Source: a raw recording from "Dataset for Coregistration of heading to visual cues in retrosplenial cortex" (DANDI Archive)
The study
Awake mice are head-fixed under a two-photon microscope in an air-floated circular chamber with wall cues. A motor turns the chamber and the mouse walks with the floor, so its heading relative to the cues changed while its head stays still. The authors ask how retrosplenial cortex aligns the sense of heading with visual landmarks.

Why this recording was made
It is one of many, from a 'light fade' session in female mouse SKKS091; whether lights were on is not recorded. It was not chosen for what it shows and may be uneventful. One greyscale panel shows excitatory cell bodies and neuropil expressing GCaMP6s (transgenic, Slc17a7-Cre), brighter when a neuron fires. The clip lasts 53.7 s (180 frames, about 0.3 s apart; 3 raw frames averaged each), an excerpt of a longer recording. Pixels are 1.82 µm (binned 2x2), field about 690 µm wide; lightly smoothed, fixed contrast, no motion or bleaching correction; possibly rotated or mirrored. Chamber still 0.0-3.8 s, then turning at about 20 degrees/s to the end; back at the starting heading (-78 degrees) at 22.4 and 40.7 s. Brief single spikes cannot be resolved.

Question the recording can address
Does fluorescence of individual cells or neuropil change over the clip, and does any change relate to chamber movement or heading?

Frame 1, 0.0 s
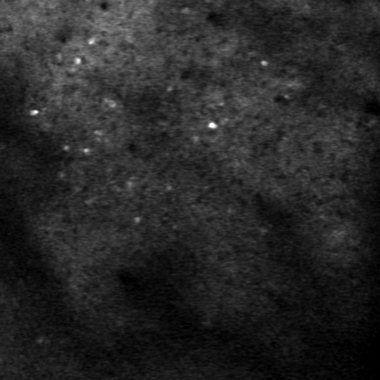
Retrosplenial cortex is imaged here between chamber movements, with only a sparse set of its excitatory neurons bright against a dim mesh of neuropil. These neurons receive visual input as well as head-direction signals, which in other work arrive largely through the anterior thalamus (PMC10932540), so the area is well placed to tie heading to landmarks. Spiking opens voltage-gated calcium channels, and the calcium that enters brightens GCaMP6s. Because the sensor decays over roughly a second, it reports bursts and sustained firing better than single spikes.

About half a dozen compact, soma-sized cells stand out, while others are faint. One dim cell shows a ring, as expected when the sensor fills cytoplasm but is kept out of the nucleus. Small dark holes in the neuropil are probably quiet or unlabelled cell bodies and nuclei, and the broad dark bands are probably shadows of surface vessels. A single frame cannot tell firing from high resting calcium or heavy, nucleus-filling sensor expression, so the brightest cells need not be the most active. Only the chamber is known to be still; the mouse may not be.

The mouse's heading is fixed relative to the cues at −78 degrees. Rotation will sweep its heading through full turns; a heading-tuned cell should brighten again at the same angle on each pass, whereas a movement-driven cell should change at rotation onset.

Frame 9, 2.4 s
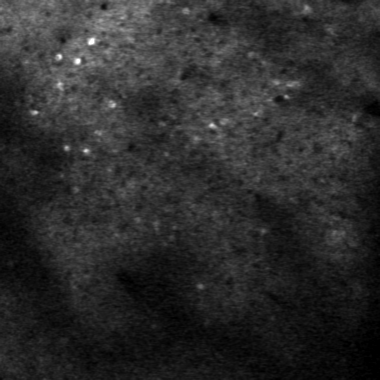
Retrosplenial neurons are already changing their activity while the chamber is still, with different cells rising and falling at once. The brightest central cell, one near the left edge and one at upper right dim over a second or two. That pace fits GCaMP6s shedding calcium after an earlier burst, so part of their initial brightness was probably activity rather than heavy expression alone.

Meanwhile, an upper-left cell brightens from about 1.5 s, and a neighbour and another cell just below it join by 2.4 s. A faint soma also emerges in the dim lower tissue, probably as new firing raises calcium. The neuropil brightens across the field too, by roughly a tenth from 0 to 2.4 s, which suggests a gentle shared increase in input beneath the opposite changes of single cells.

Heading is constant and rotation has not begun, so neither explains this turnover. Ongoing network activity, arousal or the mouse's own movements could. Opposite changes in cells that hold their positions argue against sideways drift, although a small focal shift could contribute, especially to brief dips near 1 s.

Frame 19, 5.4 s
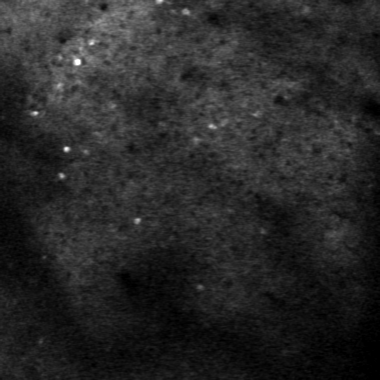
Retrosplenial cortex shifts to a different set of active neurons around rotation onset. Within about 0.3 s of the chamber starting to turn, the left-edge cell, the brightest central cell, the left cell of a close pair and one near the top step up together, with no tissue shift to explain it. The first two then begin to fade, as if after one burst, while the left cell of the pair keeps brightening as its partner declines. Two more below the pair emerge clearly only by 5.4 s. One upper-left cell, its neighbour and several upper-right cells sink toward the neuropil, probably clearing calcium after firing slows.

The head stays still while the chamber turns, so vestibular rotation signals, a major drive to retrosplenial angular-velocity cells in other work (PMC8823706), should be absent. Moving cues, walking or a preferred heading could drive the early step; heading has advanced only about 30 degrees. So few cells step up that one onset cannot exclude coincidence. The upper-left cell had intensified by about 2 s, before rotation, and a soma touching it lights up by 3.3 s.

Neuropil peaks near 4.2 s, barely above its earlier level, then falls by about a seventh by 5.4 s. A small focal shift near 5 s may add to the fading.

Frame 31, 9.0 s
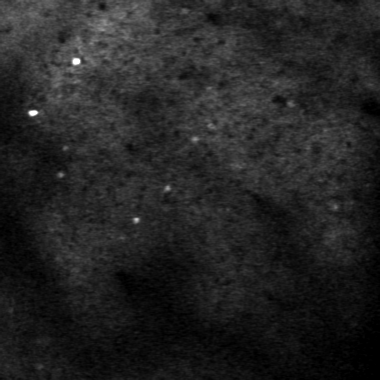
Retrosplenial activity keeps moving between neurons as heading advances from about 30 to 100 degrees past its starting value. The upper-left cell dips slightly by 6.6 s, then brightens abruptly by 7.2 s; the left-edge cell begins rising by 6.6 s and surges alongside it. Both stay bright through 9.0 s, which suggests strong bursts or continued firing layered on GCaMP6s's slow decay, although clipped brightness may hide an early decline. A cell in the middle of the field also emerges at 7.2 s and persists.

Meanwhile, the left-side cell below them fades from about 6 s, several cells near the top sink away, and activity in the central pair passes to the lower cell. Such opposite changes make a shared focal shift unlikely. Neuropil keeps losing brightness, by roughly a tenth over the interval, while the tissue is nearly steady, so shared input to the area is probably easing even as these few cells fire harder.

These rises come over 2 s after rotation onset, so they are not simple onset responses. Heading or newly visible cues could drive them, but so could spontaneous activity or walking. Heading tuning predicts renewed brightening near 25–27 s.

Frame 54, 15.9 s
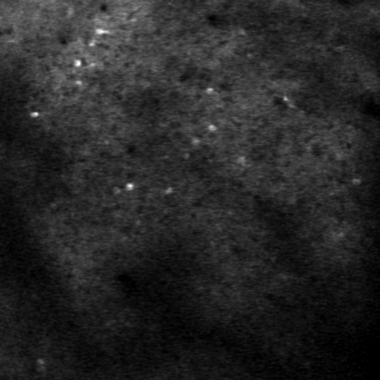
Two long bouts of retrosplenial firing wind down while other neurons take over, as heading advances from about 100 to 235 degrees past its starting value. The upper-left and left-edge cells stay bright until roughly 13.5 s, too long for GCaMP6s decay after one brief burst, so they probably kept firing. The left-edge cell dims gradually; the upper-left cell drops clearly by 14.7 s. The two left-side cells below them fade by about 11 s, and a lower one more slowly.

Meanwhile, three cells switch on close to 12.6 s, near 170 degrees: the upper cell of the central pair, a new cell left of centre that is brightest at 15.9 s, and, more briefly, the upper-left cell's right-hand neighbour. Neuropil also stops falling at about 12 s and partly recovers, so a modest shared input may have returned. Since rotation is steady, speed alone cannot explain this turnover; heading, cues or behaviour could. Heading tuning predicts that all three cells return from about 31 s.

Several small spots and thin, process-like streaks in the upper tissue sharpen from about 15.5 s. Tissue has drifted about 3 µm since 13.5 s, so a focal shift may contribute there, and to the upper-left cell's dimming.

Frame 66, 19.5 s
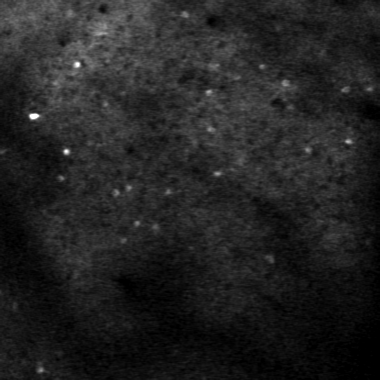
Retrosplenial cortex recruits a wider set of neurons as heading advances from about 235 to 305 degrees past its starting value. Between about 17.1 and 18.9 s, scattered cells brighten at upper right, on the left side and below the left-of-centre pair. Neuropil rises with them, by roughly a sixth from 16.8 to 18.3 s, then drops below its earlier level by 19.5 s. Near-simultaneous recruitment with a neuropil swell suggests shared drive, perhaps walking or arousal, without requiring common heading tuning.

The left-edge cell surges again by 18.3 s and the upper-left cell by 18.9 s, about 210–230 degrees beyond their earlier joint surge. That weakens a single preferred heading for either, though two preferred headings or common behavioural input remain possible. Meanwhile, the upper-left cell's neighbour peaks near 17.4 s and fades by 18.9 s, and the left-of-centre cell dims after 17.7 s as its partner briefly brightens.

The tissue jumps by several micrometres from 17.1 to 18.9 s, fitting a body movement, so refocusing may reveal some faint cells, but the handover between neighbours points to real activity.

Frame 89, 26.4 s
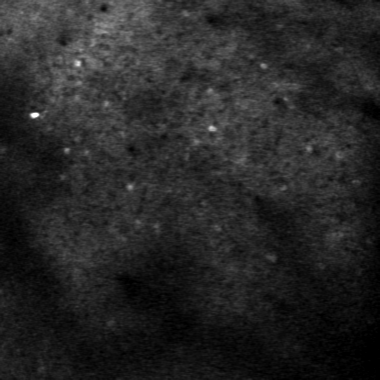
The burst of shared recruitment subsides and retrosplenial activity narrows to fewer neurons as the mouse passes its starting heading at 22.4 s and reaches about 80 degrees beyond it. Most upper-right cells and the cell near the lower-left corner lose much of their signal by 26.4 s, consistent with less firing and calcium clearance; the left-side cell fades, fires again around 24.6 s and fades once more. The right cell of the left-of-centre pair peaks around 21.9–24.0 s while its partner stays dim.

The second pass now tests heading tuning, and it fails for the central pair. The upper cell is bright at 26.4 s, but on the first lap it had already dimmed by this heading. The lower cell, active there on the first lap, stays faint. The upper-left cell shows no fresh surge like that at 7.2 s, which further weakens a single preferred heading. The left-edge cell stays saturated, leaving its prediction untested.

Neuropil swings by about a fifth, with troughs near 20.7, 22.8 and 25.2 s while the tissue holds focus. Many cells dip with it, so rhythmic shared input is possible, but bright and vessel-shadowed tissue scale alike, so a change in light or detection remains possible.

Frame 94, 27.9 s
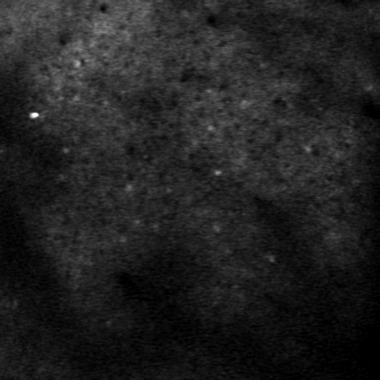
Retrosplenial firing passes to another small set of neurons as heading advances from about 80 to 110 degrees past its starting value. The upper cell of the central pair drops between 26.7 and 27.0 s and keeps fading, consistent with firing slowing and calcium clearing. On the first lap it was already dim through these headings, so this burst does not repeat by angle.

A cell below it, invisible at 26.7 s, appears by 27.0 s and stays bright. That fast rise and persistence fit a burst reported by GCaMP6s. The same cell fired around 18.6, 21.6 and 24 s, across very different headings, so one narrow preferred heading is unlikely; if heading did drive this burst, it should return near 45 s. Another cell further down brightens by 27.0 s, then declines, and the upper-right cell sinks into the neuropil by about 27.3 s.

The left-edge cell stays bright but begins to lose its clipped core. Neuropil falls by about a sixth from 27.0 to 27.9 s while the tissue stays in place. That could be a shared lull in input or an optical change, and it may exaggerate the fading of single cells.

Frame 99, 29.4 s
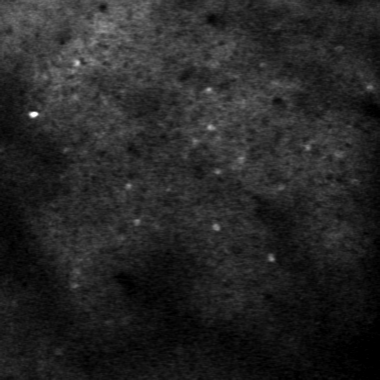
Retrosplenial cortex recruits a scattered group of neurons late in this interval, as heading advances from about 110 to 140 degrees past its starting value. After a field-wide low until about 28.5 s, the central cells brighten from 28.8 s. Two cells in the lower tissue become prominent at 29.1–29.4 s, along with a fainter one to their left, ending brighter than at 27.9 s. Neuropil rises with them, by nearly a fifth.

Such near-synchrony suggests a shared input, as in the earlier recruitment near 270–290 degrees. Its recurrence at a different heading favours walking or arousal over common heading tuning. The tissue also shifts about 5 µm between 29.1 and 29.4 s, so refocusing could sharpen some somata together. Against focus alone, the cell that appeared at 27.0 s fades until 29.1 s, as if clearing calcium, although its slight recovery at 29.4 s may be optical.

The central pair's upper cell brightens here about 40 degrees before its first-lap onset heading and shares the rise with other cells, so it gives no support for tuning. The left-edge cell dims slightly but remains bright.

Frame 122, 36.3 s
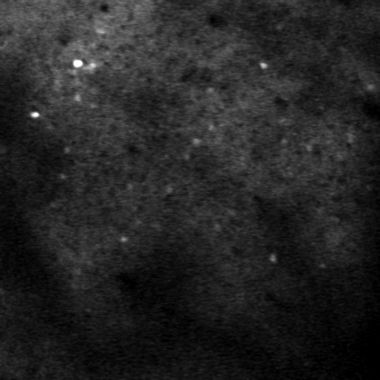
Retrosplenial activity spreads across many neurons, then passes to a few, as heading advances from about 140 to 275 degrees past its starting value. From about 30.9 to 32.4 s, cells on the right, in the centre and in the lower tissue brighten together, and neuropil swells by about a fifth before falling back by 33.9 s. Shared input fits this, but the tissue shifts by several micrometres and upper-tissue streaks sharpen too, so body movement and refocusing probably contribute.

Clearer bursts follow: the left-side cell is bright from 31.8 to 33.0 s, and a lower-left cell surges by 32.4 s. Both fade stepwise to 36.3 s, slowly enough to suggest tapering firing as well as calcium clearance.

The upper-left cell surges between 31.5 and 32.1 s, sags near 34.2 s, then climbs to its brightest at 36.3 s, when its neighbour and an upper-right cell also brighten. Both fired near this heading on the first lap, making them modest heading candidates, but the neighbour stayed dark near 170–180 degrees, where it had also fired. The left-of-centre cell predicted to return near 31 s does so only amid the shared rise, giving weak support.

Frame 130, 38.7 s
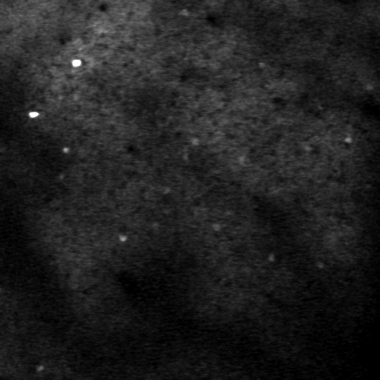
Retrosplenial activity again passes between neurons as heading advances from about 275 to 320 degrees past its starting value. The upper-left cell's neighbour fades between 36.6 and 37.2 s, near 290 degrees, about where it faded on the first lap. It was dark before rotation began, which keeps it among the better heading candidates, although its earlier first-lap burst near 175 degrees has not repeated.

The left-edge cell, which had been declining since about 33 s, surges again by 37.8 s, near the heading of its first-lap surge at 18.3 s. A second preferred heading is therefore possible, although clipping hides its full response and it has also surged at other headings. A left-side cell peaks near 37.8 s, a right-hand cell emerges by 37.8 s and then weakens, and a lower-left corner cell appears and persists. All three joined in near this heading on lap one, but shared arousal or walking could also recur.

Central and lower cells brighten briefly at 36.6–37.2 s as tissue shifts, so refocusing may contribute. The upper-right cell fades progressively, consistent with calcium clearance. Neuropil falls by about a sixth between 37.5 and 38.7 s, so shared input may be easing as well.

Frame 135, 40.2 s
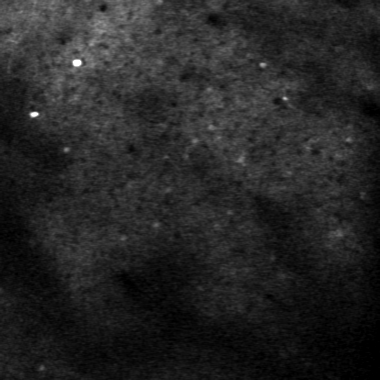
Retrosplenial firing shifts toward the upper tissue as heading advances from about 320 to 350 degrees past its starting value. A dim upper-right cell brightens within about 0.3 s, by 39.0 s, and stays bright, as expected if a burst loads it with calcium. A smaller spot nearby, perhaps a small soma or a process crossing the focal plane, is faint at 39.9 s and clear at 40.2 s.

Meanwhile, the left-side cell, the right-hand cell and one in the lower-left tissue fade over about a second, consistent with calcium clearance after firing slows. The right cell of the left-of-centre pair is barely above the neuropil, although its first-lap peak near the starting heading had begun by the equivalent angle, so it does not repeat on time.

A central cluster and a diffuse right-hand patch also strengthen from about 39.6 s. They do so as neuropil recovers across the whole field, by nearly a fifth from 38.7 to 40.2 s with little tissue movement, so shared input or a change in light probably contributes alongside local activity. The upper-left and left-edge cells remain very bright.

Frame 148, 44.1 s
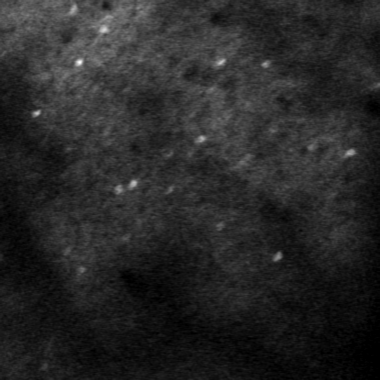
Retrosplenial firing passes from the upper-right tissue to the centre as the mouse crosses its starting heading again, from about 350 degrees to 65 degrees beyond it. The upper-right cell and the small spot beside it fade by about 42.0 s, consistent with calcium clearance. The left-edge cell also begins a gradual decline from about 41 s. Meanwhile, the right cell of the left-of-centre pair emerges at 40.8 s, peaks near 42.0 s and weakens by 43.5 s. It was also bright around this heading on the first return, but it fired still more strongly at 13–18 s at quite different angles, so it is at best broadly tuned. A right-hand cell follows by 42.9 s and a central cell by 43.5 s, while a lower-right cell persists from 42.0 s.

The widespread change at 44.1 s is probably brain movement: somata smear together and many appear at once, while the upper-left and left-edge cells drop within 0.6 s, probably too fast for GCaMP6s clearance alone. Neuropil sinks until about 42.5 s, then climbs by nearly a quarter from 43.2 to 44.1 s. That climb starts as the tissue begins to move, so walking or arousal could drive both, though the changing focal plane also contributes.

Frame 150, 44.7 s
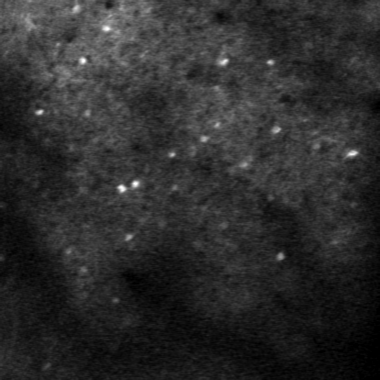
Brain movement, more than neural firing, governs which retrosplenial neurons appear bright as heading advances from about 68 to 80 degrees past its starting value. The upper-left and left-edge cells nearly vanish at 44.4 s and return at 44.7 s. GCaMP6s cannot shed and regain calcium that fast, so these somata probably left the focal plane and came back. The left-of-centre pair's left cell follows the same course, and the tissue ends about 5 µm from its 44.1 s position, perhaps because the mouse shifted posture or stride.

Some activity may lie underneath. A right-hand cell strengthens, and a cell below the left-of-centre pair appears at 44.7 s, but neither rise can be separated from refocusing. The lower cell of the central pair flashes at 44.4 s near its first-lap heading, then dims by 44.7 s; it stayed faint there on the second lap, so refocusing is the likelier cause. Neuropil brightens steadily through the movement, by about a sixth, which fits a shared increase in input with walking or arousal, although the new focal plane could itself be brighter.

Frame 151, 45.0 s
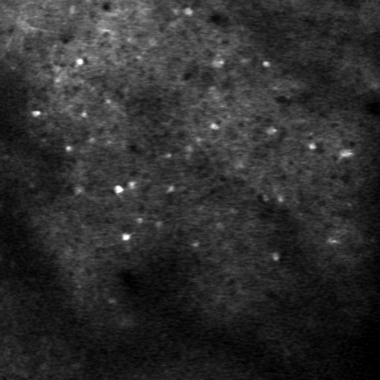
The brain is sliding back after its jolt, so much of this interval's turnover in retrosplenial cortex probably reflects which somata are in focus rather than new firing. Within 0.3 s the tissue moves about 5–10 µm, farther on the right than the left, reversing most of its earlier sideways displacement; the uneven movement means it probably deforms or tilts. Thin processes and small dark cell-body holes sharpen in the upper-left tissue, much as streaks did at 15.9 s. The bright soma above the upper-left cell collapses to a thin streak, and small lower-left cells vanish, too fast for GCaMP6s clearance.

Other somata emerge together on the left side and near the top. The cell below the left-of-centre pair brightens further, while that pair's right cell dims beside its still-bright partner. Neighbours can sit at different depths, so opposite changes do not reliably exclude a focal shift here. Still, neuropil is now brighter than at any earlier time, so a shared surge of input, perhaps with walking or arousal, may be recruiting some of these cells.

At about 85 degrees, the cell first seen brightening at 27.0 s stays dark near its predicted return, though the changed focus makes this an unfair test.

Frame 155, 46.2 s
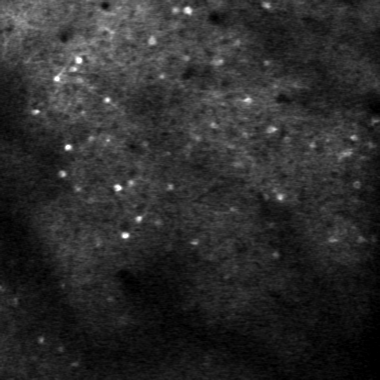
Retrosplenial neurons join a broad bout of activity one after another, as heading advances from about 85 to 110 degrees past its starting value. The tissue drifts only about 3 µm, and its dark cell-body holes and fine processes persist, so the new focal plane is roughly holding and gradual changes are better evidence of activity than the jumps before.

A soma below and left of the upper-left cell brightens by 45.3 s with a thin process, probably its dendrite, running toward that cell. A second soma appears between them at 45.9–46.2 s, as does one on the left side, while another to the right of the upper-left group climbs steadily; such successive onsets suggest separate bursts within the bout.

Meanwhile, a central soma, several right-hand cells, the right cell of the left-of-centre pair and the left-edge cell fade over about a second, consistent with calcium clearance. Slow depth drift could mimic some of this, and uncertain cell identities prevent a fair third-pass heading test. Neuropil eases by about a tenth from its peak but stays about a third brighter than before the movement, so shared input probably remains high.

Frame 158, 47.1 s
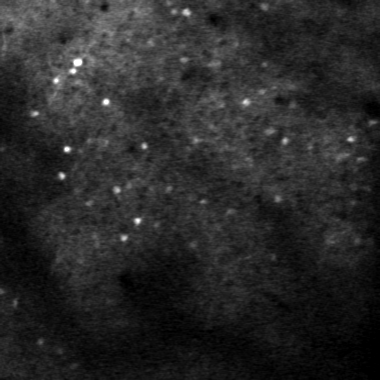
Retrosplenial firing seems to strengthen in the upper-left group and start in a few scattered neurons while others wind down, as heading advances from about 110 to 125 degrees past its starting value. The upper-left cell and the soma just below it brighten by 46.5 s and stay bright, and the cell to their right keeps climbing until about 46.8 s. By 46.5 s new somata also emerge left of centre and on the right; their persistence fits bursts reported by GCaMP6s.

Meanwhile, what is probably the left cell of the left-of-centre pair fades steadily, as do a soma below it and some right-hand cells, consistent with calcium clearance.

Fine dendrite-like processes near the upper-left group thin out by 46.8 s as tissue drifts about 5 µm, so the focal plane is holding imperfectly, and abrupt appearances could be refocusing. Neither the headings nor the cell identities allow a clear tuning test. Neuropil declines by about a tenth, so the shared component of this bout is easing while individual cells are still being recruited.

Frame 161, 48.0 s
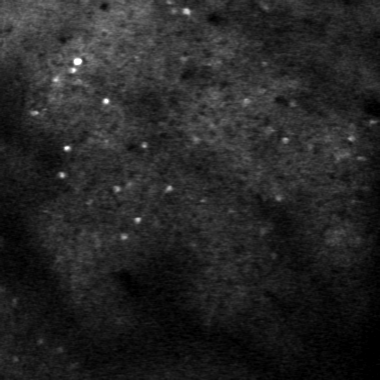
Most of the recently active retrosplenial neurons are winding down as heading advances from about 125 to 145 degrees past its starting value. The right-hand soma fades steadily toward the neuropil, the lowest soma of the upper-left group drops mainly after 47.4 s, and somata on the left side and below the left-of-centre pair dim more gently, as does the left-edge cell. Uneven decline over roughly a second fits calcium clearance after bursts stop. Neuropil falls by a further tenth, so the decline looks shared. Tissue moves only about 2 µm, though a slight depth drift could add to the shared dimming. The upper-left cell stays saturated, so its firing cannot be judged.

Against this trend, a soma in the middle of the field, faint until 47.7 s, brightens by 48.0 s, probably from a fresh burst. It matches the position of the cell that first emerged at 7.2 s and faded through this heading on the first lap. It stayed dark here on the second lap, so the new burst does not support heading tuning.

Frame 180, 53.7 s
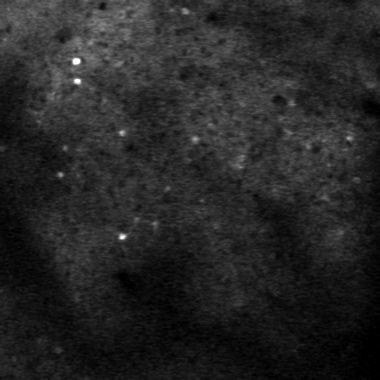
Retrosplenial firing keeps winding down, then passes to a new set of neurons as heading advances from about 145 to 255 degrees past its starting value. Most recently active somata fade unevenly until 51.0 s. The soma right of the upper-left group dims over more than 3 s, slower than GCaMP6s clearance alone, so its firing probably tapers. The left-edge cell sinks smoothly into the neuropil over the whole interval, ending one of the longest bouts in the clip.

A soma left of centre emerges by 49.8 s, is brightest around 51–52 s, then weakens. Between 51.9 and 53.1 s, a soma below the upper-left cell and one in the lower-left tissue brighten strongly, and central and right-hand cells more modestly. Their persistence to 53.7 s suggests bursts, though shared input or refocusing could contribute, since tissue drifts about 3 µm. The soma below the upper-left cell is distinct from that cell's right-hand neighbour. It rose weakly near 200–240 degrees on the first lap but not on the second, so heading support is slight.

Neuropil shows no sustained response here. Across the clip, cells clearly change, but heading and behaviour remain inseparable.

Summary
Retrosplenial excitatory neurons fired in a sparse, shifting pattern. Their calcium entry brightened GCaMP6s, which blurs spikes over about a second. In other work, this area combines visual and head-direction input (PMC10932540). While the chamber was still (0–3.8 s), some cells already faded as others rose and neuropil brightened. A few cells stepped up within about 0.3 s of rotation onset; otherwise rotation brought turnover. The upper-left and left-edge cells surged together at about 7.2 s and stayed bright until about 13.5 s, and both surged again at 18–19 s. Many cells joined together at 17–19 s, 31–32.5 s and 44–47 s, each time with brighter neuropil and tissue movement. Around 44.1–45.0 s brain movement changed which somata were in focus, limiting later comparisons. The left-edge cell then faded out by 53.7 s, when a soma below the upper-left cell and one in the lower-left tissue were bright.

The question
Yes for change, no clear answer for heading. Individual cells clearly changed, as comparing 0.0, 19.5, 36.3 and 53.7 s shows. Neuropil changed too: it fell by roughly a quarter from 4.2 to 12 s and swelled with the three recruitment bouts; part of this could be focus or light level. Turnover began before rotation, and the few cells rising at onset are too few to exclude chance, so a link to chamber movement is unproven. Across 74 bright cells, activity on the first two laps matched no better at the same heading than at shifted headings. A few remain candidates, chiefly the upper-left cell's neighbour (about 17.4 and 36.6 s), an upper-right cell (about 18 and 36 s) and a right-hand cell (19.2 and 37.8 s), but each also fired at other headings or could follow recurring behaviour. The right cell of the left-of-centre pair, bright near the starting heading on two returns, fired most strongly elsewhere. Unrecorded walking and arousal leave tuning undecided.

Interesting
1. Two cells stayed bright across wide heading ranges. Persistent firing could hold a behavioural state or memory signal, but high resting calcium or sensor expression could contribute. Their surges and fades make some activity likely; the duration of firing is uncertain because brightness clips. Unclipped recordings with a nuclear-excluded sensor, or targeted electrophysiology, would test this.

2. The left-of-centre pair, about 23 µm apart, were partly independent: the right cell fired alone from 12.6 s, the left joined as it faded near 18 s, and both rose at 31 s. Neighbours may receive different inputs plus a shared one. I am moderately sure they differ, but have no evidence that one inhibits the other; different depths could also mislead. Volumetric imaging, then stimulating one cell, would test this.

3. Neuropil, many cells and tissue movement rose together in three bouts at different headings. Walking or arousal could drive retrosplenial input broadly, over and above any heading code. My confidence is moderate for a shared drive and low for its cause, since focal shifts accompany each bout. Tracking walking and pupil size while correcting depth would test it.

